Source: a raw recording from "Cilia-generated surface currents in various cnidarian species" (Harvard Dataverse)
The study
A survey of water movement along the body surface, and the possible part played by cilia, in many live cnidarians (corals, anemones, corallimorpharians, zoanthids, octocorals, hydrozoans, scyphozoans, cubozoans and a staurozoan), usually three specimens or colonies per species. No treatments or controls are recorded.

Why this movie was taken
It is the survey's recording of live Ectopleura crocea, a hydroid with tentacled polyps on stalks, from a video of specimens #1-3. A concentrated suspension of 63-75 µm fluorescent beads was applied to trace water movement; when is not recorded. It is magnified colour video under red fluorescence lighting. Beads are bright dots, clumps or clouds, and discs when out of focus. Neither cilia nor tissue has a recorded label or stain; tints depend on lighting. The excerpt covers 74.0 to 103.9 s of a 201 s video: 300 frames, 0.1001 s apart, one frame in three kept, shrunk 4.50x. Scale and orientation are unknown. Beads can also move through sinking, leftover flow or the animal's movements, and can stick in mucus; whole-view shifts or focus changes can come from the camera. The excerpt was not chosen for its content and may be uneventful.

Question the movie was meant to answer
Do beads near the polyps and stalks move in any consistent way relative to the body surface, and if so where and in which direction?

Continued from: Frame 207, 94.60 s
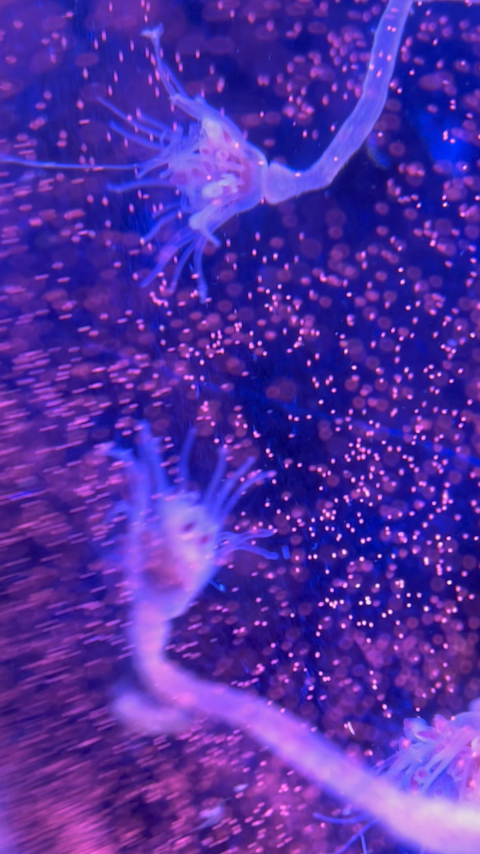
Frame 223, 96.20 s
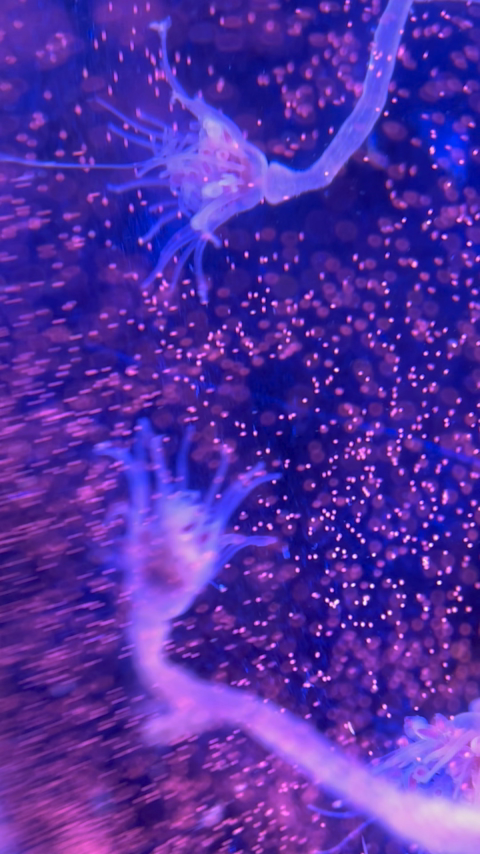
The body at the lower stalk's bend behaves like a small animal clinging to the colony. Its free end pulls in by 94.9 s, and by 95.1 s soft projections appear on the opposite, hydranth-facing side of the stalk. By 95.7 s it is back on the outer side, then swings outward again by 96.2 s. It reverses in fractions of a second around nearly the same contact point while nearby beads keep drifting slowly one way, so a passive strand or an eddy would not readily do this. A caprellid amphipod is a reasonable guess: these crustaceans grip their perch with the hind legs and sway the front body, and they are abundant on some other hydroids [PMC6074802].

The lower hydranth does not visibly recoil; one lower open-water tentacle lifts beside its neighbour while the forward crown spreads slightly. The upper hydranth's longest tentacle straightens a little, probably as its muscle relaxes, and the third hydranth's tentacles extend farther out over the lower stalk.

The reversed bulk drift continues, and the animal's stirring would confound any surface-flow reading near this bend.

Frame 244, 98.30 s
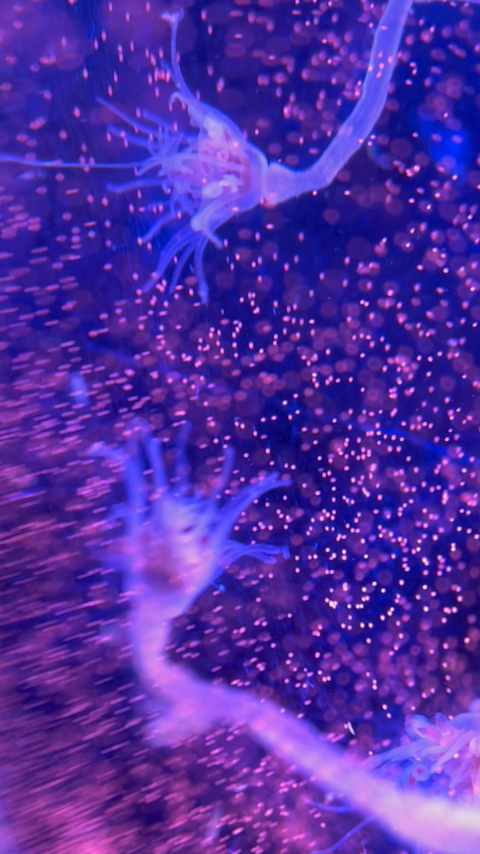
A small pale animal probably swims the length of the lower hydranth without provoking a feeding response. It appears beside the neck by 96.6 s, passes the outer flank and forward tentacles, clears their tips by about 98.0 s and heads toward the upper polyp. It holds a steady five or so stalk widths per second, some twenty times the speed of the beads around it and not in their direction, so neither the water nor cilia on the polyp are carrying it. Because the tentacles it passes do not grasp, it is probably at another depth. The clinging body stays at the stalk bend, so this is a separate animal.

The crowns keep adjusting. The lower hydranth's two upper open-water tentacles converge while the small group below them fans apart, and the upper polyp's longest tentacle straightens away from the mouth, probably through uneven muscle tone and relaxation. The third hydranth's tentacles are now spread well clear of the lower stalk.

The water outside the upper stalk still runs toward the hydranth, the reverse of its initial direction, while elongated beads beside the lower crown stay nearly in place, as lens-stretched, stuck beads would.

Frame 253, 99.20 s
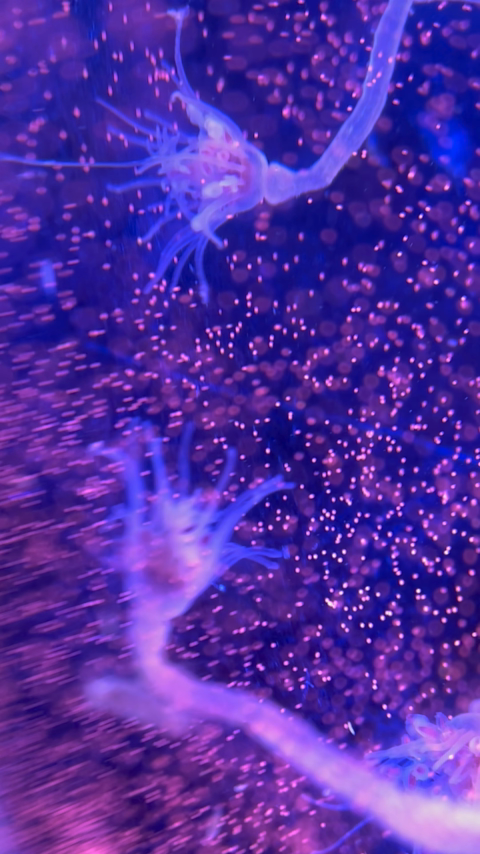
The body clinging at the lower stalk's bend makes its clearest independent movement yet. From a blunt stub at 98.3 s, its free end reaches outward by 98.6 s, and by 98.8 s it is a long, curved body with dark water between it and the stalk. Its end then swings toward the hydranth by 99.2 s, while its other end overlaps the stalk. Unfolding and lifting around one contact area, with the stalk still and nearby beads not sweeping the same way, strongly favours a small clinging animal, still unidentified. The hydranth does not recoil.

The polyps change little. The upper one's longest tentacle straightens slightly more, probably through continuing relaxation, while its neck keeps the same width, so there is no sign of gastrovascular fluid filling it. The third hydranth holds its tentacles spread.

The separate swimmer keeps moving steadily away from the lower crown toward the upper polyp's side, far faster than the beads. Bulk drift toward the upper hydranth continues outside its stalk, and no bead follows tissue alone, leaving ciliary transport unsupported.

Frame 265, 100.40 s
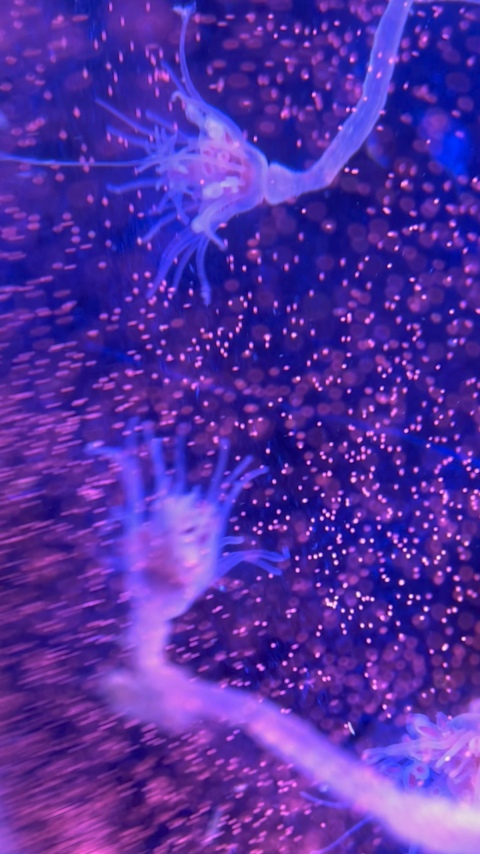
The lower hydranth makes another partial closing movement on its open-water flank. Its two upper tentacles, which had lain together with their tips outward, swing toward the mouth axis mainly between 99.4 and 100.0 s, then hold as separate tips. The lower group stays extended, with one shorter tentacle coming clear of it. The tips move several times faster than the slow drift beside them, neighbouring beads are not swept along and the stalk holds, so local contraction of oral-side tentacle muscle is likelier than a push from the water. No bead reaches the mouth.

The clinging body draws its free end back toward the stalk bend, mostly after 99.8 s, so it reaches out and retracts around the same contact area, as a small animal would.

The swimmer crosses the line of the upper polyp's long, straight tentacle without bending it, so it is probably at another depth. That polyp's longest outer tentacle leans slightly farther back, while its neck and stalk hold. Water outside its stalk still runs toward the hydranth in a wide band, and no surface-following bead track appears.

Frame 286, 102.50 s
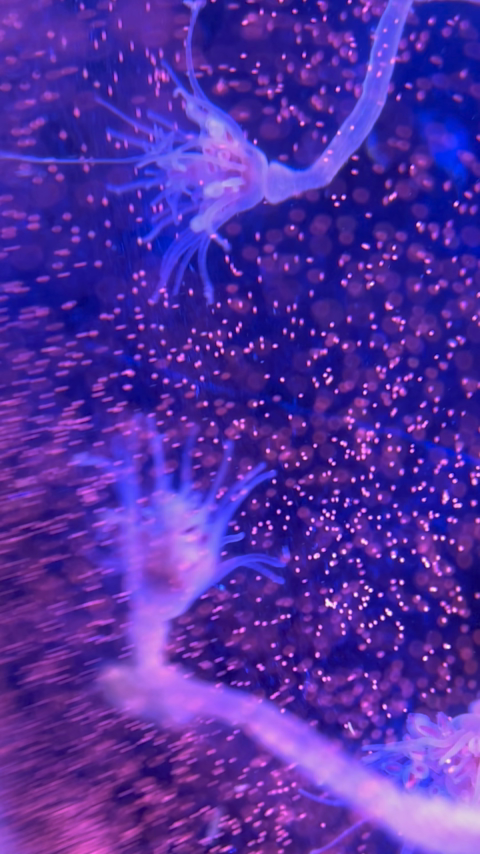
The lower hydranth undoes its partial closure. Its two upper open-water tentacles swing gradually outward, away from the mouth axis, and their tips draw closer together, while the outermost forward tentacle leans farther out on the opposite flank. The body and stalk stay put. Opening in both directions again fits relaxing oral-side tentacle muscle better than a uniform push from the water, and restores catching area after a closure lasting only a second or two. The lower tentacle group mostly holds.

The upper polyp's longest tentacle leans slightly farther back from the mouth. Beads stream past it at about one stalk width per second from the stalk-base side toward the hydranth, so the tentacle is extending against the current and its own muscle tone or relaxation is the likelier cause. The neck and its junction with the stalk keep their width.

That stream crosses open water on both sides of the upper stalk and opposes the flow at the start of the excerpt, so it is bulk flow and not transport by the polyp. The clinging body remains compact at the stalk bend. Beads stuck off the lower tentacles keep their arrangement, and none visibly tracks along tissue.

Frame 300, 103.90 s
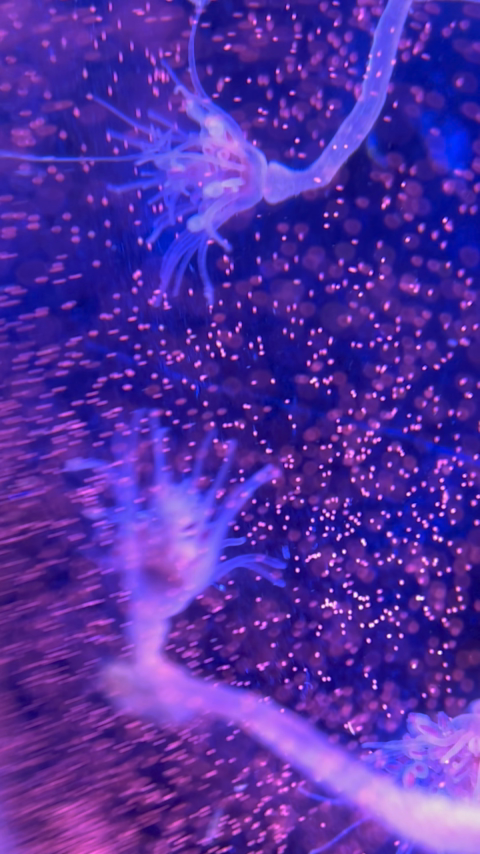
The lower hydranth carries on reopening its catching crown, now more slowly. Its outermost forward tentacle leans a little farther out and the forward tips spread slightly. On the opposite flank, the two upper open-water tentacles continue to converge until their tips nearly overlap. The body and stalk stay still, so this probably continues the slow relaxation of oral-side tentacle muscle, with uneven tone between neighbours. The upper polyp barely changes apart from its longest tentacle, which edges farther back against the stream, and the third hydranth holds its tentacles spread. The clinging body stays compact at the stalk bend.

Off the lower tentacles, the brightest beads keep their place while free neighbours drift slowly toward the polyp. That mix fits stuck beads beside slowly moving water. Beads running along the upper stalk toward its hydranth are part of a broad stream that extends into open water and has reversed since the start, so they do not mark a surface current. This excerpt therefore shows no consistent surface transport. It cannot exclude a thin ciliary current, which these large beads, the residual flow and the defocused surfaces could hide.

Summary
Each Ectopleura hydranth holds stinging tentacles out on a perisarc-stiffened stalk, using tentacle epithelial muscle to set how wide the crown stands, while surrounding water brings food. At 74.0 s the water was swirling, the upper crown was half open and the lower looked more closed. The water between the polyps slowed about tenfold by 84 s, turned round at about 85 s and then drifted slowly the other way. Both crowns widened by 80.1 s while the flow weakened, so muscle relaxation probably mattered more than passive bending. The lower polyp partly closed at about 87 s, reopened, turned one tentacle inward near 93 s, closed partly again near 100 s, and ended wider than it began. The upper polyp flicked its longest tentacle toward the mouth at 80.1–80.5 and 87.7–88.1 s, later straightening it. A third hydranth beside the lower stalk spread its tentacles from about 90 s. Stalks held still and no prey capture was seen. A small clinging animal climbed the lower stalk from 80.4 s and reached and retracted at its bend until the end.

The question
Beads moved consistently only with the bulk water. At 74 s they crossed the upper stalk toward the side the mouth faces, while beads between the polyps travelled toward the upper stalk. Outside that stalk beads ran toward its base at about 1.5 stalk widths per second near 77 s, stopped near 87 s, and ran toward the hydranth at about 0.8 stalk widths per second by 98 s. Speeds were similar close to the stalk and several widths away, and the direction reversed, so this is probably decaying stirring and not ciliary transport. I saw no bead movement that belonged to a tentacle, hydranth or stalk surface. The cluster beside the lower hydranth was stuck, and the long streaks are stationary or slow beads stretched by the lens. Large beads, defocus and residual flow mean a thin or weak ciliary current cannot be excluded.

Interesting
First, the lower polyp's inward tentacle movements near 87, 93 and 100 s came 6–7 s apart. The tips moved several times faster than nearby beads, so muscle is the likely driver. They could reflect pacemaker-driven flexion, known in related *Tubularia*. Confidence in the rhythm is low, since there were only three, of unequal strength, and the first followed the turn of the current. Longer recordings in still water, with electrical recording and a reversible muscle relaxant, would test this.

Second, single tentacles moved against their neighbours, as at 80.3, 87.9 and 93 s, suggesting local muscle control alongside whole-crown postures. Confidence is moderate to high for the upper polyp, whose flicks outran the water about tenfold. Tracking tentacles in three dimensions, then touching single tentacles, would test the control.

Third, the animal on the lower stalk stepped along it and swayed from a fixed hold without visible polyp recoil. A caprellid amphipod is likely: another excerpt of this same video (145.0–174.9 s) shows a slender, curved, limbed animal of that build clinging at a hydranth's base, and caprellids are abundant on some other hydroids [PMC6074802]. Confidence is high that it is a clinging animal, moderate on the group and low on any relationship. Focused imaging, collection and comparing bead flow and polyp behaviour before and after removal would test this.

